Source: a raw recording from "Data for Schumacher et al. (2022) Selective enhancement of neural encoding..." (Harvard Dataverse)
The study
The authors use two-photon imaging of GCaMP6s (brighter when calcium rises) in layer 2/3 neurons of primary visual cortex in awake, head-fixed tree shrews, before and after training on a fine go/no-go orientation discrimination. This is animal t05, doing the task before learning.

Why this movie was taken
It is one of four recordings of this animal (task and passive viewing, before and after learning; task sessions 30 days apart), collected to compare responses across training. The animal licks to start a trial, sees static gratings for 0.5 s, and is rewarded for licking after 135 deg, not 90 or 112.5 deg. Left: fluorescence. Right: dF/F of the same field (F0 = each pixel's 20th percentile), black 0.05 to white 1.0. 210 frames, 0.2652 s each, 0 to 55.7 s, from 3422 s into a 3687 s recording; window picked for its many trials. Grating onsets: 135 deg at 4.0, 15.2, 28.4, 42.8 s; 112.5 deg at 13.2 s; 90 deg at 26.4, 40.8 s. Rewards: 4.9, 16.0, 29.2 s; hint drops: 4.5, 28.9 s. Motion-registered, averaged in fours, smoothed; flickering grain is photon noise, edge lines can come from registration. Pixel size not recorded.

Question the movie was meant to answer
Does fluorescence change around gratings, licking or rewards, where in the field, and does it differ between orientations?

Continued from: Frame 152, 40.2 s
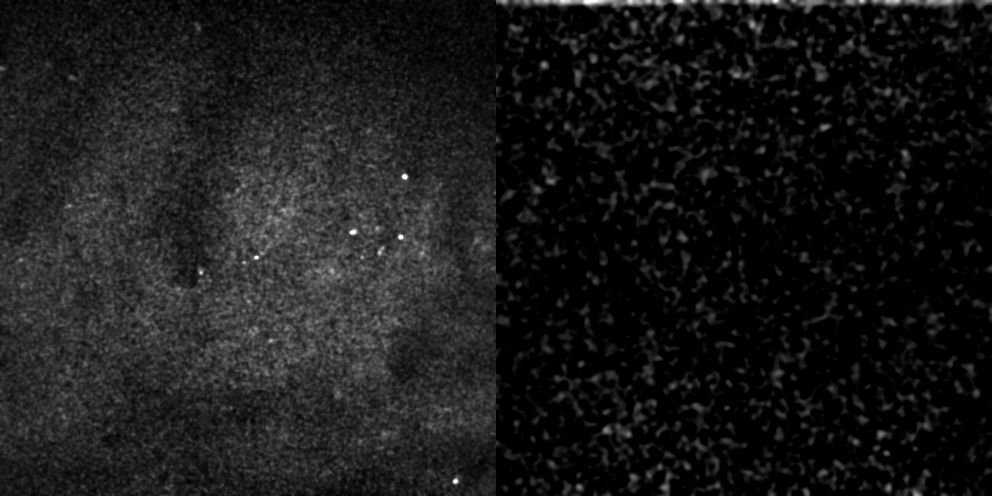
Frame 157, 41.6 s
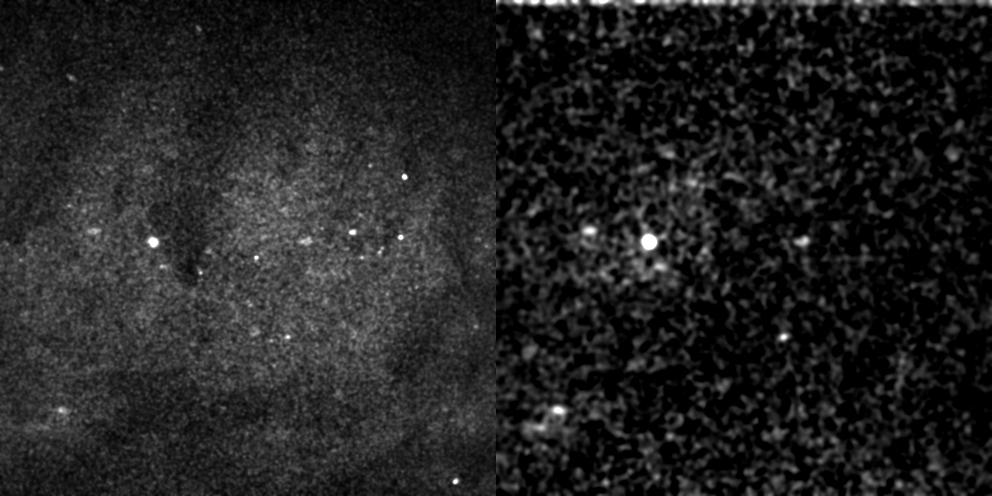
The second 90 deg grating drives a sparse set of neurons again, at the same sites as the first 90 deg response: the leading cell with its close neighbour, the mid-field cell and the distant lower-flank pair. These are very probably the same cells, which makes this a repeatable visual response. The leader also answered 112.5 deg just as strongly, so repetition shows reliability, not a preference for 90 deg alone. The network is silent at 40.8 s. The leader, beside the dark vessel-like band, appears at 41.0 s and saturates dF/F by 41.3 s, having been barely visible at rest, which points to a burst of spikes.

Two neighbours and the lower-flank pair follow weakly at 41.3 s. They strengthen by 41.6 s, just after the grating ends, as the mid-field cell becomes clear. One lower cell also appears that did not stand out in the first 90 deg trial. This delay probably combines weaker or later firing with GCaMP6s lag. The faint rise around the leader may be neuropil calcium. The fine resting texture is stable, so a depth shift is not needed to explain this ordered build-up. No hint or reward precedes it.

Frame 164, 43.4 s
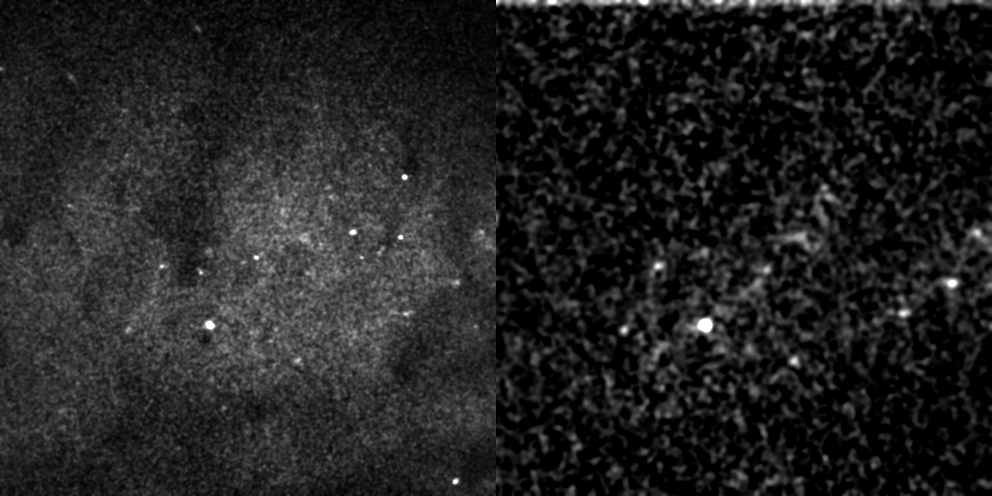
The network again switches from its 90 deg neurons to its 135 deg neurons, with almost no overlap. The mid-field, lower and lower-flank cells fade by 42.1 s, while the 90 deg leader and its close neighbour last longer, probably from a larger calcium load. The leader is a small remnant by 42.6 s and a trace at 42.9 s, and no second wave follows. The grain darkens across the whole field too, so a brightness or focus change may exaggerate this recovery.

Right at 135 deg onset, a different cell emerges at 42.9 s and saturates dF/F by 43.2 s. It is probably the previous trials' leader, making its preference near 135 deg more convincing. By 43.4 s, far-flank cells, weaker neighbours and the diagonal neuropil haze have joined. With no hint drop or reward, this build-up needs neither, weakening the hint contribution I allowed at 29.3 s.

This go trial has no listed reward, so whether the late group now appears can help separate reward from delayed visual activity.

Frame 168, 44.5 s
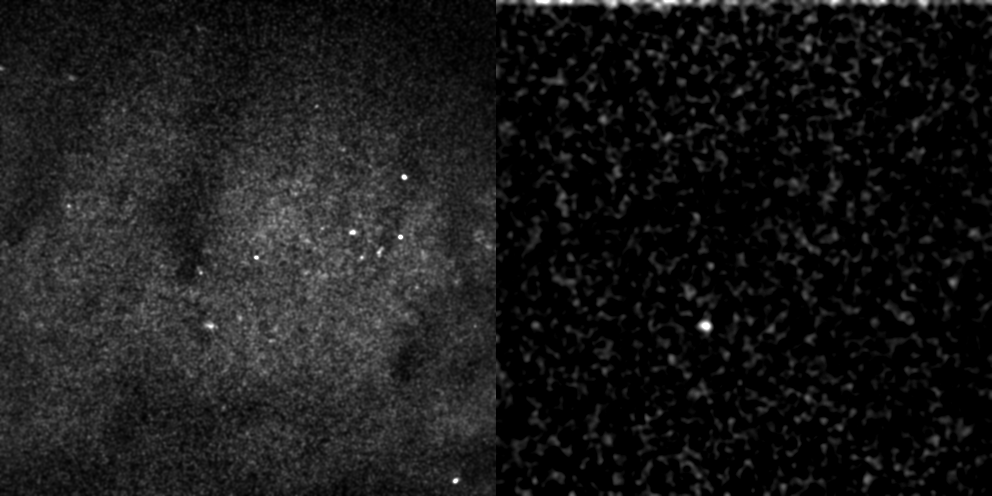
The network's fourth 135 deg response clears without a visible late group so far, unlike the three rewarded trials. There the first late cells began about 0.8 to 1.2 s after grating onset; here, by 1.7 s, only a faint spot near the leading cell has come and gone. A delayed 135 deg response with fixed timing should have appeared, so something tied to the animal's state or behaviour, such as licking, reward or engagement, is now the better explanation. The missing reward may mean the animal did not lick in time, so these remain inseparable. In the third trial the strongest late cell waited until almost 3 s after onset, so its silence at this point does not yet mean it will stay silent.

The visual response still outlasts the grating. At 43.7 s, neuropil haze is broad and a thin line leads to a far-flank cell, probably a calcium-filled dendrite or axon. The line and haze fade from 44.0 s, the far-flank cells by 44.5 s, and the leader shrinks but persists, consistent with calcium clearance from a larger load. Grain darkens field-wide, so dimming may exaggerate the decline and hide weak late cells, but probably not strong ones like those seen before.

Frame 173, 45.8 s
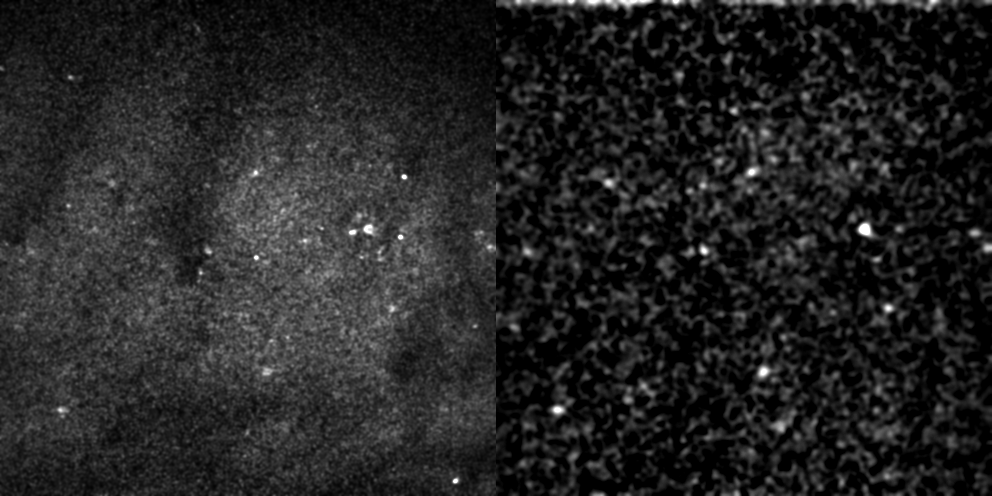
The network falls nearly silent, then recruits its late group again without a new grating, hint or reward. The 135 deg leader fades to a trace by 45.0 s and is nearly gone by 45.3 s. Just then, a cell among the persistently bright points emerges weakly, and it saturates dF/F by 45.6 s, probably through a burst of spikes. It is the strongest late cell of the rewarded trials. The lower late cell joins it, and by 45.8 s so do others in the upper mid-field, beside the vessel-like band and on both flanks, at sites that also fired late in the earlier trials.

This starts about 2.5 s after grating onset, later than the first late cells of the rewarded trials. The same group firing on an unrewarded trial shows that reward is not required, and its shifting delay argues against a delayed visual response with fixed timing. A late, unrewarded lick, an eye or body movement, or a change in arousal could drive it. The field-wide grain brightens too, but the fine texture stays in focus and the rises are staggered and compact, which favours firing.

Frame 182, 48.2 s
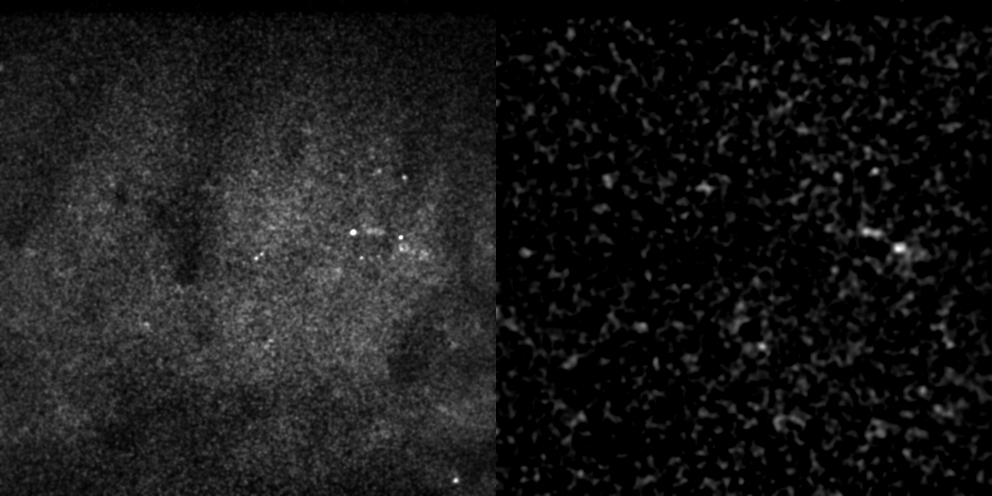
The network passes activity through successive small groups, with no new grating, hint or reward. Most of the scattered cells fade by 46.6 s, but the strong cell among the persistently bright points stays saturated until 46.9 s, probably through repeated spiking. Two upper mid-field sites brighten at 46.9 s, then weaken as a lower cluster switches on at 47.4 s. One of its cells saturates dF/F within a local haze, as expected if nearby axons and dendrites are active too. The cluster is nearly gone by 48.0 s, while a different cell near the bright points emerges and strengthens by 48.2 s.

Similar local rounds followed rewarded trials two and three, so this one shows that reward is not required; late licking, arousal or spontaneous recurrent activity remain possible. Between 46.9 and 47.4 s the registration edge disappears and some persistent points dim, so a depth shift probably exaggerates the strong cell's abrupt loss and may change which cells are in view.

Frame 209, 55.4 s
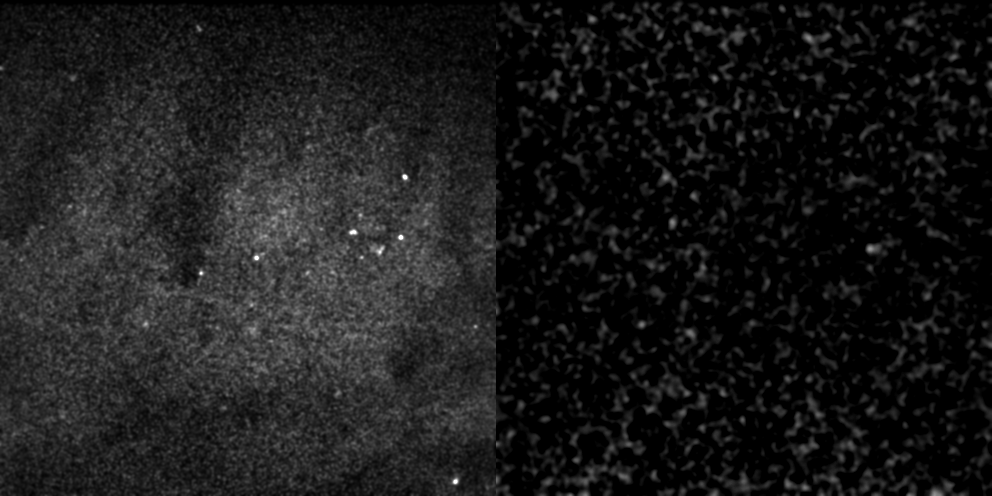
The network settles back to rest, ending the sequence of small local rounds that followed the fourth 135 deg trial. The neuron near the bright points that was strong at 48.2 s stays strong until about 49 s, then is a weaker remnant at 49.6 s and at grain level by 50.6 s, as expected when spiking stops and calcium is cleared. A second compact site, at the opposite lower flank, saturates dF/F between 48.7 and 49.3 s and fades by about 50.5 s. It may be a neuron, but several fixed bright points are dimmed until 49.3 s, so a depth shift may have brought this site into view and hastened its loss. The neuropil shows no coordinated rise. The plane then looks stable, which makes the following quiet more convincing.

One small site among the bright points glows weakly from 52.8 s to the end of this stretch, and the lower-flank site glows weakly again from 54.6 s. Both exceed what noise produces at random places in the quiet network, so low-rate spontaneous firing is possible, but so is slight focus drift.

With no grating for 12 s, this rest supports visual drive for the onset-locked 90, 112.5 and 135 deg responses, while licking and arousal remain unresolved for the later rounds.

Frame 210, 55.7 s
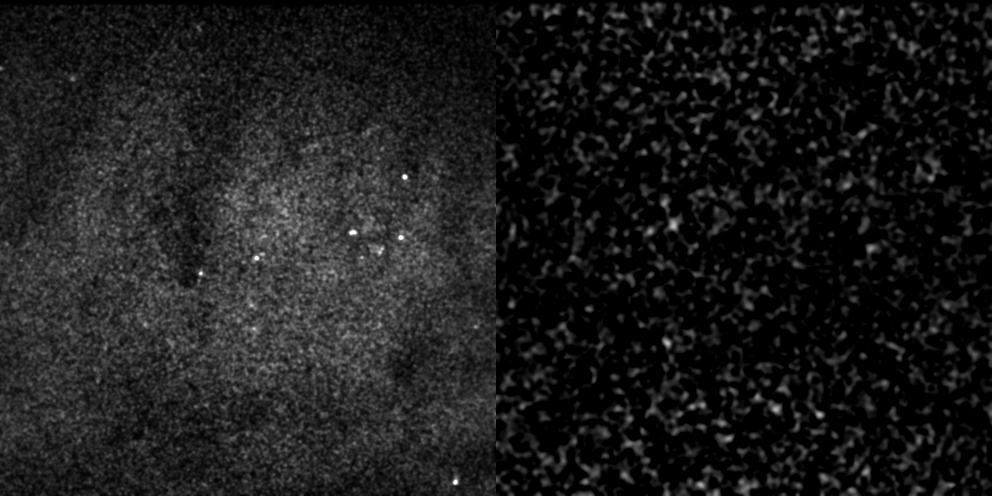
The network stays near rest as the recording window closes, with no neuropil patch rising above photon noise. The small site among the persistently bright points still glows weakly and the lower-flank site is fading, so low-rate spontaneous firing may continue in one or two cells. The other spots are no stronger than frame-to-frame flicker, so none counts as firing.

Across the movie, the 135 deg grating drove the same leading site four times with a diagonal neuropil haze, and the 90 deg grating twice drove a different leader and its neighbours. The single 112.5 deg grating recruited both leaders, the 135 deg one at reduced strength, plus cells of its own, as expected if neighbouring angles share broadly tuned neurons. These differences existed before learning. The late group fired after all four 135 deg gratings, including the one without a listed reward, but not in the two seconds after 90 or 112.5 deg. Because every non-target grating here was followed by 135 deg two seconds later, a slower response to the non-targets could not be seen. Licking, eye movement, arousal or a delayed go-related signal could drive the group; lick times would be needed to decide.

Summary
Layer 2/3 neurons turn visual input into spikes, which open calcium channels and brighten GCaMP6s. Here a mostly silent network answered each grating with sparse cells, often with neuropil haze, then returned to rest as calcium cleared. The 135 deg grating drove one strong neuron at the same place in all four trials (4.5, 15.5, 28.8 and 43.2 s). The 90 deg grating twice drove a different leader with the same neighbours (26.9, 41.6 s). The 112.5 deg grating recruited both: the 90 deg leader at full strength, the 135 deg leader at a little over half strength, and further cells of its own (13.6 s). These non-target responses faded without a second wave before the next grating. After the three rewarded trials, other cells rose close to reward (from 4.8, 16.0 and 29.3 s), and clustered rounds followed at 18.7 and 31.7 to 32.2 s. In the fourth trial, without a listed reward, largely the same late cells fired from 45.3 s. The network ended near rest.

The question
The movie answers partly. Fluorescence clearly changes around gratings: quiet tissue precedes compact cellular rises at 4.5, 13.6, 26.9, 28.8 and 43.2 s. Responses are scattered through the middle, lower and flanking tissue. They differ between orientations in a graded way. The 135 deg leader rises about threefold over rest after 135 deg, less than twofold after 112.5 deg and not at all after 90 deg. The 90 deg leader responds equally to 90 and 112.5 deg and not to 135 deg. The neuropil haze also shifts, toward the 90 deg leader's side for 90 and 112.5 deg. The 112.5 deg result rests on one trial. In the same animal's recording after learning, cells at matching places keep these preferences, so they are stable tuning. Reward-related change is unresolved but reward is not required: the late cells begin at or before reward, fire without it at 45.3 s, and in trial three the strongest one waits until about 31.5 s. Without lick times, licking cannot be judged. Learning effects need all four recordings.

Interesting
First, the late group is real and recurrent, but its trigger is not fixed. Before learning it followed every 135 deg grating, after 0.8 to 1.2 s in rewarded trials and 2.5 s in the unrewarded one. In the after-learning recording, cells at the matching places are silent after both rewarded 135 deg trials, yet fire after an unrewarded 135 deg, a 112.5 deg and a 90 deg grating. Neither reward nor the target angle alone explains that; licking errors, eye movement or arousal might. In mice, frontal axons reaching V1 carry licking signals modulated by reward (PMC9247711). Confidence is moderate that reward is not the trigger, low about what is. Lick, pupil and eye tracking would test this.

Second, cells of the 112.5 deg cluster fired again with no grating, one at 17.8 s and another at 35.4 s. Stimulus-driven neurons therefore also join spontaneous or state-related rounds. Confidence is moderate that neurons fired, since focus was stable at both times; measured depth shifts make the activity near 18.7 and 47.4 s less certain. A calcium-independent reference channel would help.

Third, the 135 deg haze runs diagonally from the leading cell (29.3, 43.4 s), and a thin line led to a far-flank cell at 43.7 s. Tree shrew V1 has an orientation map (PMC9524828), and horizontal axons are known to link cells of similar preference, so this may be such a network. This is a guess. Orientation and retinotopic mapping, then tracing axons from the leader, would test it.

